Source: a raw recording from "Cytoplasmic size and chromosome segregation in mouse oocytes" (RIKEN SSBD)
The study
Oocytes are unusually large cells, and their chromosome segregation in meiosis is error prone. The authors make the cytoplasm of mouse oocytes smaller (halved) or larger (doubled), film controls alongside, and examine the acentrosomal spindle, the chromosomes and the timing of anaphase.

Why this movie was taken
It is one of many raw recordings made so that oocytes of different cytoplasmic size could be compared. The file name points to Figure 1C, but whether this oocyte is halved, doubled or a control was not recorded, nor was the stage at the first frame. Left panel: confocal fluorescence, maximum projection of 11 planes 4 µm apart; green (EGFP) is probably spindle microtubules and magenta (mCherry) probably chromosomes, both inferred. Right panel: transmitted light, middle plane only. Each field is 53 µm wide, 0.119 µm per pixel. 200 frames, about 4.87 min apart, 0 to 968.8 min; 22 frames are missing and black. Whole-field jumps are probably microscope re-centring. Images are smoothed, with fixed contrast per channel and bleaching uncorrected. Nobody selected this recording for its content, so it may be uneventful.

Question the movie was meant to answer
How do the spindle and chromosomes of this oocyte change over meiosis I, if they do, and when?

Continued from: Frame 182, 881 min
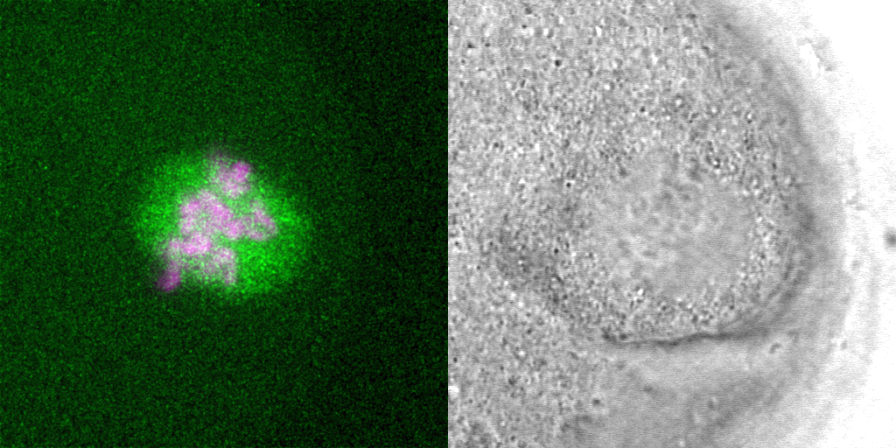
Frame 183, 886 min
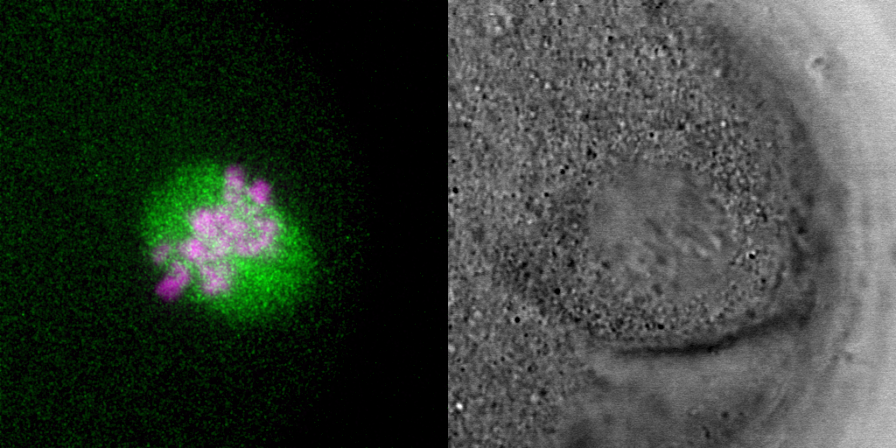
The oocyte keeps its bivalents loosely arranged across the spindle equator, still without anaphase about 9.5 hours after envelope breakdown. Several individual bodies now stand apart: two at one end of the band and a pair at the other, with the fainter member of that pair displaced toward the inner pole. The chromosomes span about 10 µm along the axis, within the range of earlier reversible scatters, and no gap separates two sets. Attachment turnover probably continues, although a tilted belt would also spread them in projection.

Chromosomes toward the outward pole enclose a wider pale area than the small loop at 876 min. This favours several overlapping bivalents around a gap over a single ring bivalent here. Short streaks along the axis in transmitted light fit bivalents under opposing pulls.

The spindle remains about 22 µm long and moves partly with the nearby fold. Its outward end may be slightly closer to the fold, but the high background at 881 min obscured its edge, so migration is not shown.

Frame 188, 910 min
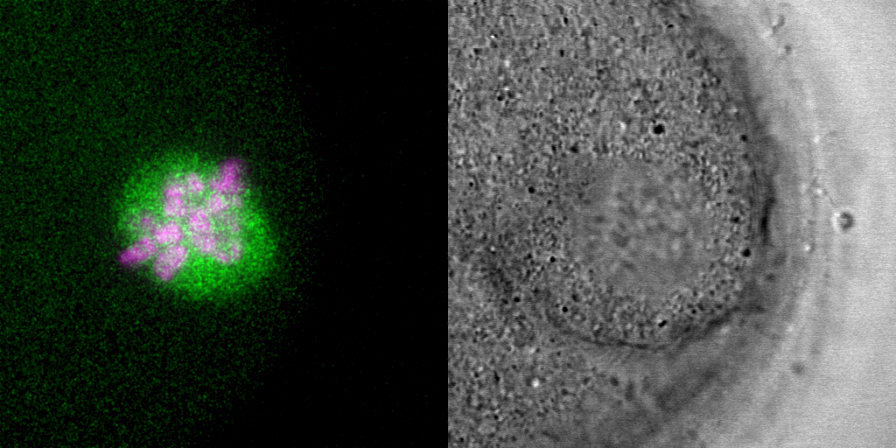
The oocyte appears to tip its spindle toward the viewer, keeping its bivalents spread in projection without anaphase, about 9.9 hours after envelope breakdown. In transmitted light the streaks seen at 886 min give way to round spots by 910 min, as expected if bivalents stretched along the spindle axis are now seen more nearly end-on. The microtubule outline changes only slightly over the same time, from about 21.6 to 20.8 µm long and a little rounder, so the extra tipping is small. True spindle shortening could contribute, since depth is not resolved here.

Roughly a dozen separate bodies or small groups span about 11–12 µm along the axis, only slightly more than at 886 min, with no gap dividing them into two sets. A tilted belt probably explains much of this, although attachment turnover may still move individual bivalents.

The straight fold near the spindle relaxes into a smooth curve, so the cell surface or its focal section has changed. The spindle still lies about 4–5 µm from it, with no polar body protruding.

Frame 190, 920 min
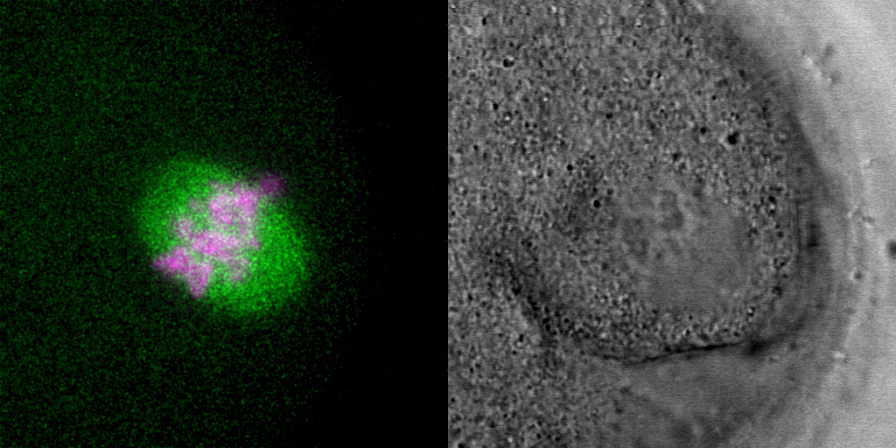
The oocyte tips its spindle back toward the imaging plane and draws its chromosomes into an equatorial band again, still without anaphase about 10 hours after envelope breakdown. The microtubule outline lengthens from about 21 to nearly 23 µm by 920 min. Over the same time the separate bodies merge into a band about 8–9 µm deep, lying across the axis. This quick joint reversal supports the tilting explanation at 910 min over true spindle shortening. Regaining length is not anaphase B, because no gap divides the chromosomes into two sets.

In transmitted light, the scattered spots give way to curved bodies near the equator, leaving a smooth, chromosome-free half-spindle toward the fold. Alignment remains loose: some bodies lie off the band toward the inner pole, and both ends project beyond the microtubules. Attachment turnover probably continues.

The nearby fold straightens and sharpens again, but the outward pole stays about 4 µm from it, so neither migration nor polar body formation is evident.

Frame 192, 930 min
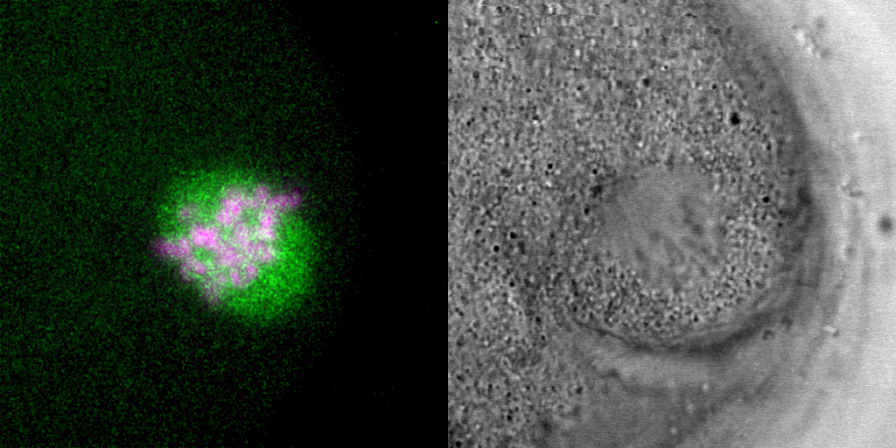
The oocyte tightens its chromosome band and then opens it again within about 10 minutes, still without anaphase about 10.2 hours after envelope breakdown. By 925 min most bivalents lie in a band about 6–7 µm deep across a 22–23 µm spindle. By 930 min they span about 11–12 µm along the axis as many separate bodies, with no gap dividing them into two sets.

Renewed tipping of the spindle probably accounts for part of this: the microtubule outline shortens to about 20 µm, and the nearby fold softens into a curve, as it did at 910 min. That pairing suggests the cell rolls and carries the spindle with it. In the middle plane, chromosomes now appear toward the outward pole, leaving the inner half clear, the reverse of 920 min, as a tilted belt would. However, they appear as streaks along the axis rather than round spots, so tipping seems weaker than at 910 min, and bivalent movement probably contributes too. No polar body forms.

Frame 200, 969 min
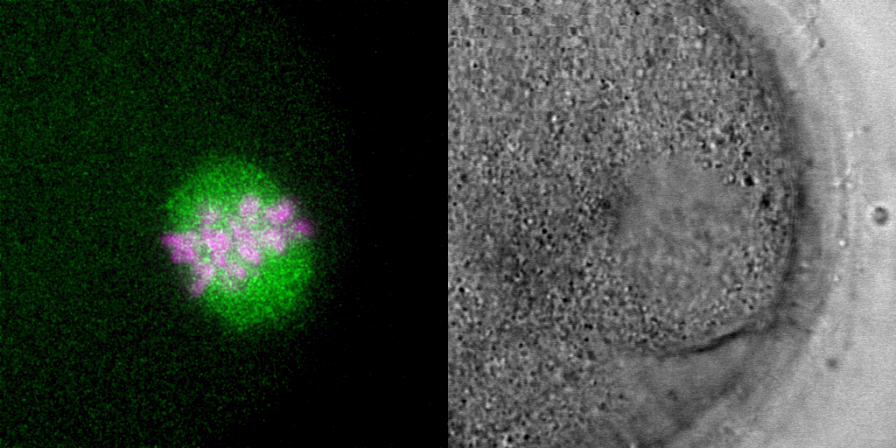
The oocyte ends the recording still in its metaphase-like state, about 10.8 hours after envelope breakdown, with no anaphase and no polar body. Its bivalents regroup from the scatter at 930 min into a tilted band about 8 µm deep by 944 min. They loosen at 949 min as one body shifts toward the inner pole, gather again at 954 min, and span about 9 µm at 969 min. The band never divides into two sets, so bivalents probably remain joined while attachments turn over and the spindle rocks.

The spindle stays about 21–22 µm long while its axis turns by a further 25–30° between 944 and 969 min, in the same direction as before; it and the chromosome band have now turned by about 130° since 745 min. Its outward pole ends about 3 µm from the fold, and its centre about 13–14 µm from the projected cell edge, against 22–24 µm when it formed. Migration toward the cortex is therefore likely, though cell rolling is not excluded.

Two other oocytes of this dataset entered anaphase about 8–9 hours after breakdown, while a third had not divided when its recording ended, so this one is late or arrested. Persistent checkpoint signalling from unstable attachments could explain that, as could incomplete maturity, imaging stress or drug treatment; the movie cannot separate these or link the delay to cell size.

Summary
The oocyte leaves prophase arrest late, builds a spindle without centrosomes and then stays in a metaphase-like state. Through 312 min a soft, shape-changing envelope holds the chromosome marker around an intact nucleolus; between 253 and 297 min the nucleus shifts from the cell centre toward one side. The envelope breaks down between 312 and 321 min, leaving condensed chromosomes, and the nucleolus is gone by 326 min, probably because Cdk1 passes its threshold. Microtubules form a dense ball among the chromosomes by 360 min. Bivalents move to its outside by 404–443 min, as in the chromosome belt known from other mouse oocytes, and the ball becomes bipolar by about 482 min, probably through motor sliding. The bivalents first gather tightly at the equator at 560–565 min, then repeatedly loosen and regroup. The spindle is about 23–25 µm long until about 815 min, then about 21–23 µm in projection, while its chromosomes look more spread; a spindle tipped out of the imaging plane probably explains much of both. From 745 to 969 min it turns by about 130° and comes to lie nearer the cell edge. No anaphase or polar body appears by 969 min, about 10.8 hours after breakdown.

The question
The movie answers this partly. Frames at 312 and 321 min bracket envelope breakdown. Those at 360, 404–443 and 482 min show the microtubule ball, the outward movement of chromosomes and bipolarity. Alignment is first tight at 560–565 min, roughly four hours after breakdown, but is not stable: bivalents scatter at 633–638, 798–828 and 930 min, and regroup at 652, 852 and 944 min. At 969 min they still form one loose band. The spindle centre goes from about 22–24 µm from the projected cell edge at 443 min to 13–15 µm at the end, so cortical migration is likely, though cell rolling could mimic it.

Segregation accuracy and anaphase timing remain unanswered because the oocyte never divides while filmed; two other oocytes of the dataset divided about 8–9 hours after breakdown. Projection mixes spindle tilt with chromosome movement. The cell is about 70 µm across, nearer a whole oocyte than a halved or doubled one, but its class was not recorded, so the delay cannot be linked to cytoplasmic volume.

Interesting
First, bivalents lose alignment repeatedly for over six hours, as at 638 and 798 min. Attachments may never stabilise, keeping the checkpoint active. I am confident of the regrouping, but only moderately of this cause, because spindle tipping mimics scatter. Three-dimensional kinetochore tracking, Mad2 imaging and checkpoint inhibition with reversine would test it.

Second, the spindle and its chromosome band turn together by about 130° from 745 to 969 min, far more than the nearby contour shifts, while the spindle sits closer to the surface. Actin forces or cytoplasmic flow could be turning it. The turning is certain; its cause and the contour's identity, perhaps a cortical fold or protrusion, are not. Membrane and F-actin labels, with acute actin disruption, would help.

Third, the resting nucleus has scattered chromatin foci without a closed ring around the nucleolus, unlike three other oocytes of the dataset, and this oocyte both resumes meiosis late and fails to divide. In other work, oocytes without such a ring mature less often (PMC8082495). The link here is a guess from one cell and a dim marker. Scoring the ring with a DNA dye before release, then following many oocytes to anaphase, would test it.

